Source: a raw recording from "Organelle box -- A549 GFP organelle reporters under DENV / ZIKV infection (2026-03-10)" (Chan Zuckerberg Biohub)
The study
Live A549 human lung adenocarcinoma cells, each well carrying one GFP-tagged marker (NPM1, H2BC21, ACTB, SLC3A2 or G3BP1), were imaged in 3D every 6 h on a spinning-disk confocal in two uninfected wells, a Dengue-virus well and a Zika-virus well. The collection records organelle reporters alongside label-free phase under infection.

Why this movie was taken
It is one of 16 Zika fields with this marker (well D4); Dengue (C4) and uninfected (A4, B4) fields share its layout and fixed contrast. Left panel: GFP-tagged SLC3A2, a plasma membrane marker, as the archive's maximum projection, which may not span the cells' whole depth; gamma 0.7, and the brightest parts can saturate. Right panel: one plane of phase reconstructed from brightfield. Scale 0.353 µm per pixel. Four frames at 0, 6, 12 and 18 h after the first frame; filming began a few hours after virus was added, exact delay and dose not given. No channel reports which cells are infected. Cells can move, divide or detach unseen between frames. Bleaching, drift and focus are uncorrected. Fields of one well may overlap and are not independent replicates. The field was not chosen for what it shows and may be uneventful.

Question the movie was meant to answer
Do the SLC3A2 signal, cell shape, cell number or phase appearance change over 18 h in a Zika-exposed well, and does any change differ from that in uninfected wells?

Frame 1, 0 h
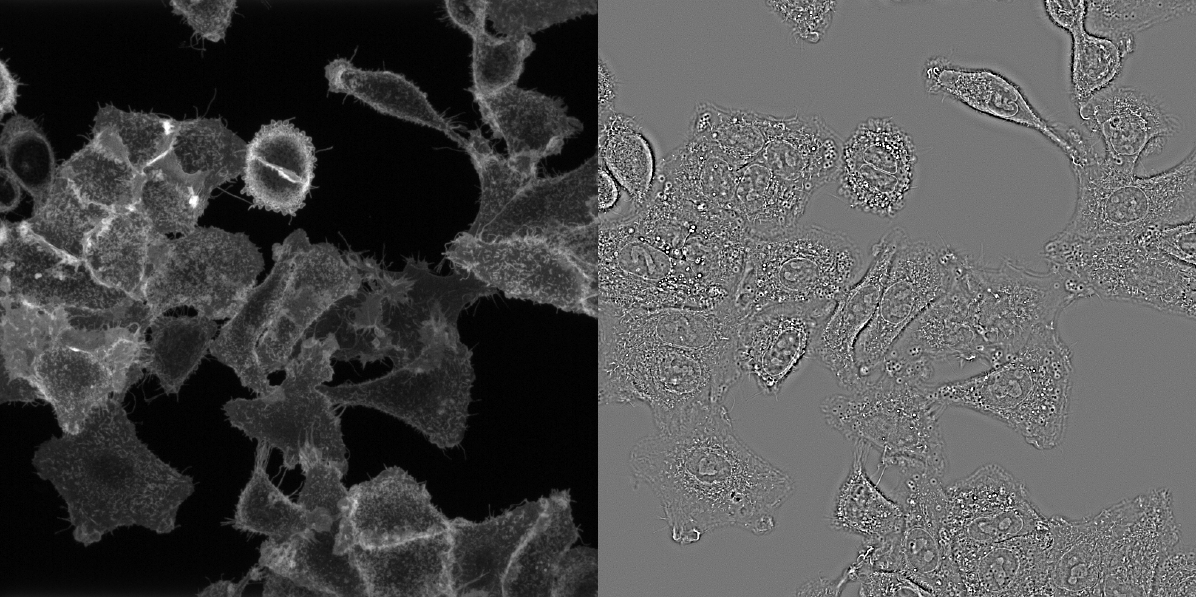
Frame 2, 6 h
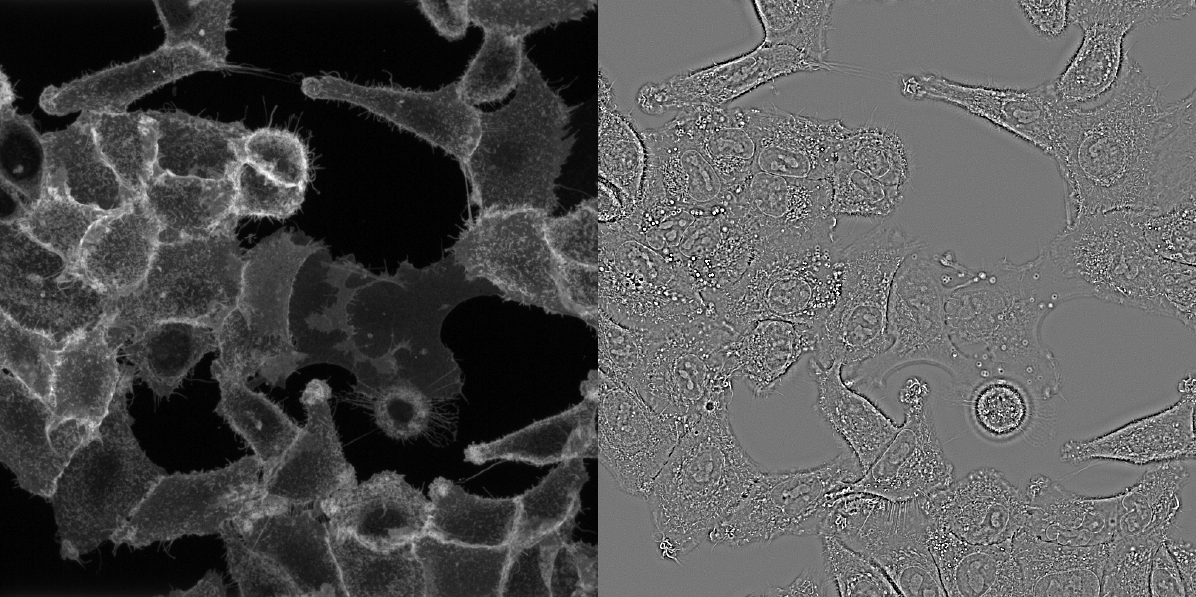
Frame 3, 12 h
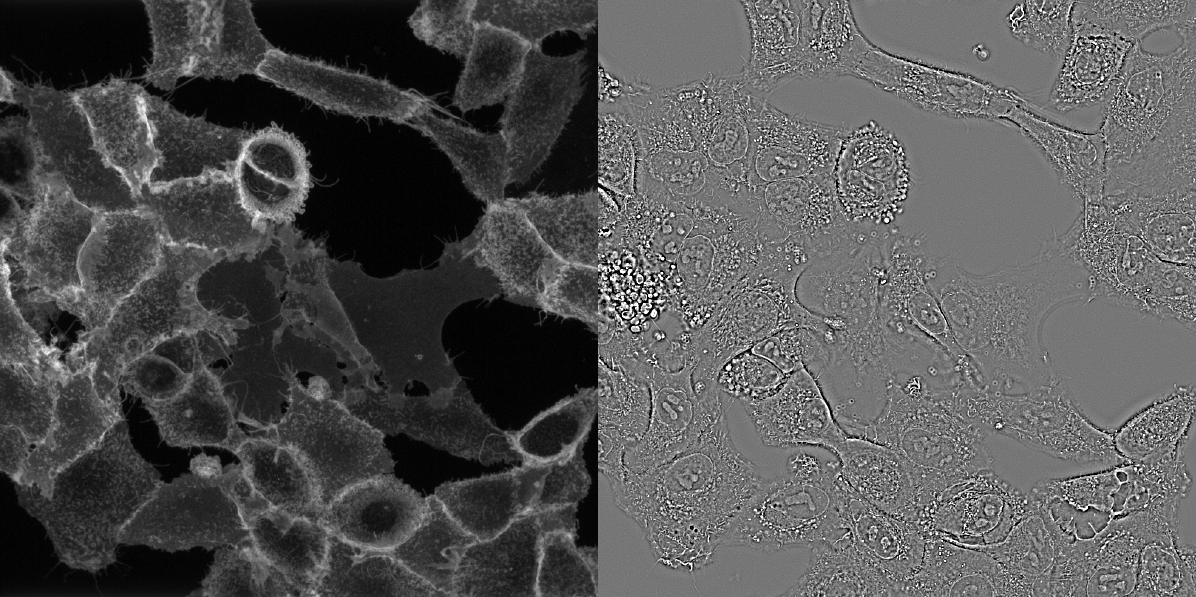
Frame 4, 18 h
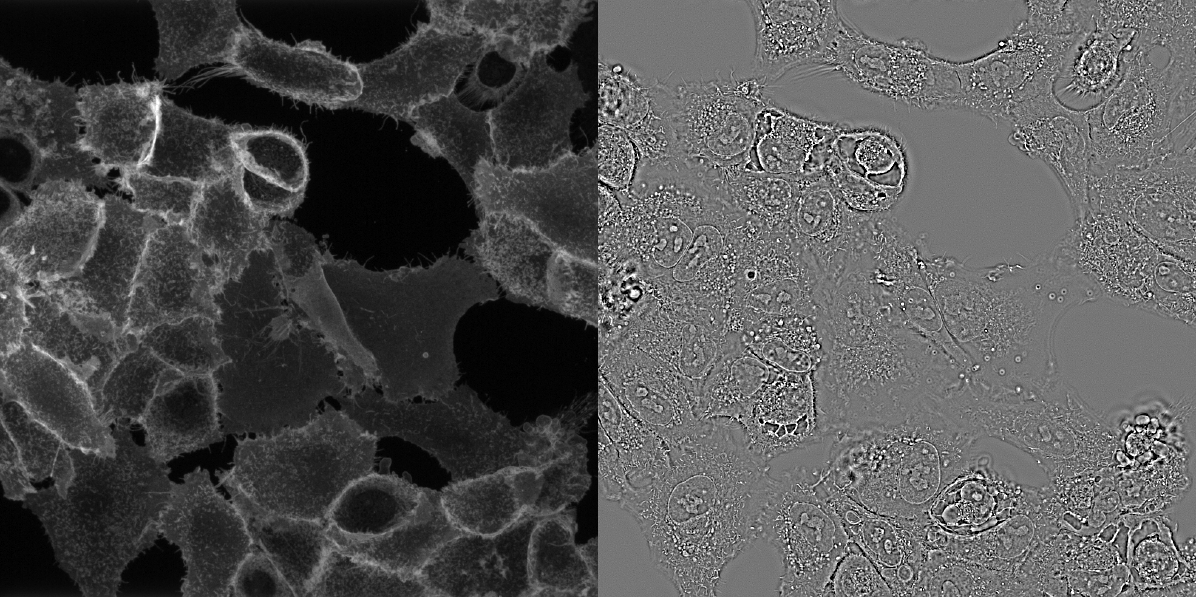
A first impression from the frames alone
Domed, dark-centred cells may be the ones that later vacuolate. Seen: a compact, dim cell at 0 h occupies nearly the same place as a ring-outlined, dark-centred cell at 6 h and a cell with scalloped clear pockets at 12 h. In the lower island, a dark-centred ring cell at 12 h occupies the place of a strongly pocketed cell at 18 h. The doublet, compact from the start, is also pocketed at the end. Inference: compact, tall shape may come before vacuolation, because of early infection, weak adhesion or prior stress. Identity across 6 h gaps is probable, not proven. The dark centre may only mean the cell top lies outside the projection. The domed cell at the far edge stays dark-centred throughout, so the rule may not be general.

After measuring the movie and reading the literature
Domed cells: a weak, unrepeated hint of vacuoles
In one Zika-exposed field, 4 of 8 domed lung cells but only 2 of 21 flatter ones had clear pockets six hours later, but a second field did not show this (1 of 3 against 4 of 25), so a domed shape is not shown to foretell vacuoles.

First, what cannot be settled: blind scoring of all Zika fields, cell height from the stack, infection, vacuole identity and fine tracking were not available. The claim that domed cells are the ones that later vacuolate therefore stays a weak, field-limited association.

Two of three named sites hold. A lower-island cell is flat at 0 h, partly domed at 6 h, ring-outlined at 12 h and pocketed at 18 h (index 1.85, 4.57, 5.68, then 5.12). The doublet is domed from the start and gains large pockets at 18 h. At the third site the 12 h 'pocket' looks like a nucleus; the true 18 h pockets belong to a cell of uncertain parentage.

Then the count. In the main field, 4 of 8 domed cells at 12 h and 2 of 21 others were pocketed at 18 h (index AUC 0.83, p=0.011). This speaks for the first reader and against my first view. At a stricter cut it is 2 of 4 against 4 of 25. In ZIKV_15, the other field with countable pockets, it is 1 of 3 against 4 of 25, AUC 0.46, p=0.82. Pooled, AUC is 0.66, p=0.10. Across both fields, 6 of 11 pocketed cells had not been domed, including the flat neighbour of the doublet. One domed cell instead went to blebbing death.

A place-based test agrees: borderline in the main field at 12 h (p=0.11; stricter 0.058), absent in the two other Zika fields then (p=0.24; 0.82), with a small early excess there (p=0.043). Uninfected fields also reach p=0.04 once. Domes occur in all six fields opened.

The best reading is that late vacuolation is the known Zika effect, reported as ER-derived and paraptosis-like (PMC6971992; PMC9555206). Large pockets were seen by eye in this field and ZIKV_15, not in two uninfected fields. It strikes cells of varied shape. Doming is mostly ordinary shape; a projection that misses the cell top can make a dark centre by itself. In some cells doming may be early damage, or be caused by swelling. The nearest opened paper, PMC9431523, reports rounding of Zika-infected A549 cultures from about 24 h, without single-cell order. What would be new is only that order, which I give 15%. The test is blind scoring of all fields with stacks and a viral reporter, filmed every 10-15 min.

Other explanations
(a) Rounding is a real early stage before vacuoles in a subset. For: lower ring cell, doublet, main-field association. Against: 6 of 11 pocketed cells not domed, ZIKV_15 AUC 0.46, no 12 h excess in ZIKV_15+12 (p=0.24 and 0.82). About 20%.
(b) Vacuolation or swelling makes the cell dome, or both come together: plausible for the lower ring (phase already abnormal at 12 h) and for ZIKV_15 (425,545), whose index jumps from 1.72 to 5.46 in the frame where phase changes. About 25% as a contributor.
(c) Dark centre is a projection effect (cell top outside the projected slab). Likely contributes to most domes; not testable without the stack.
(d) Mis-identification across 6 h: open at the upper site.
(e) Pockets are fluid gaps between cells: open, especially in ZIKV_15, where they follow cell borders.
(f) Pockets are non-specific stress or crowding: not seen in 2 uninfected fields, but there is only one Zika well.
(b)-(e) may overlap with each other and with the best explanation.

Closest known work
Nearest opened: PMC9431523 (passages read): Zika-infected A549, MOI 1; impedance falls from about 24 h with more cell rounding, detachment by about 60 h. Same virus and cell line; population level, no order of rounding and vacuoles in single cells in the passages read.
PMC6971992 (passages read): review, Zika ER-derived vacuoles and paraptosis-like death; no prior-shape rule in the passages read.
PMC9555206 (passages read): 217 of 247 infected neural progenitors vacuole-positive; no shape predictor in the passages read.
PMC7508361 (passages read): vacuolation in infected myoblasts; no doming in the passages read.
PMC5470047 (Monel 2017; not opened, not in the open collection): by title and citing papers, massive Zika vacuolation in HeLa, fibroblasts and astrocytes, seen by time-lapse; whether it reports shape beforehand could not be checked.
PMC13288479 (abstract only): Zika aggresomes in A549; not about shape.
Left as new: only a possible single-cell order, rounding then vacuoles, not established here.

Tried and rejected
Tests the claim needs but that could not be run: blind scoring of all 16 Zika fields (only 3 opened), the 3D stack (cell height), a viral reporter, an ER or vacuole marker, 10-15 min tracking.
Two automatic clear-pocket detectors were discarded: one found none where pockets are obvious; the other fired in uninfected fields and missed known pockets. The coarse-phase measure marks visible pockets but also halos, mitoses, dead cells and debris; area above threshold went 3.8 to 11.6% in the main movie from 0 to 18 h, 3.8 to 7.4% in ZIKV_15, 6.3 to 6.8% in ZIKV_12, 3.5 to 8.0% in Dengue, and 8.3 to 4.5% and 2.4 to 0.6% in uninfected. The automatic dome index also picks up background gaps and dark membrane patches.
Uncorrected tests at several thresholds; uninfected fields at 12 h also give p=0.04 (+1.5, stricter threshold), which shows how little one such p value means. The hand-picked nuclei are few, not blind, matched by place, and not independent.
Artefacts: the maximum projection may miss cell tops and can create dark centres by itself; phase is one plane, so pockets off that plane are missed; 4 frames at 6 h cannot prove identity or order. GFP drift is at most 8 px and saturation negligible.

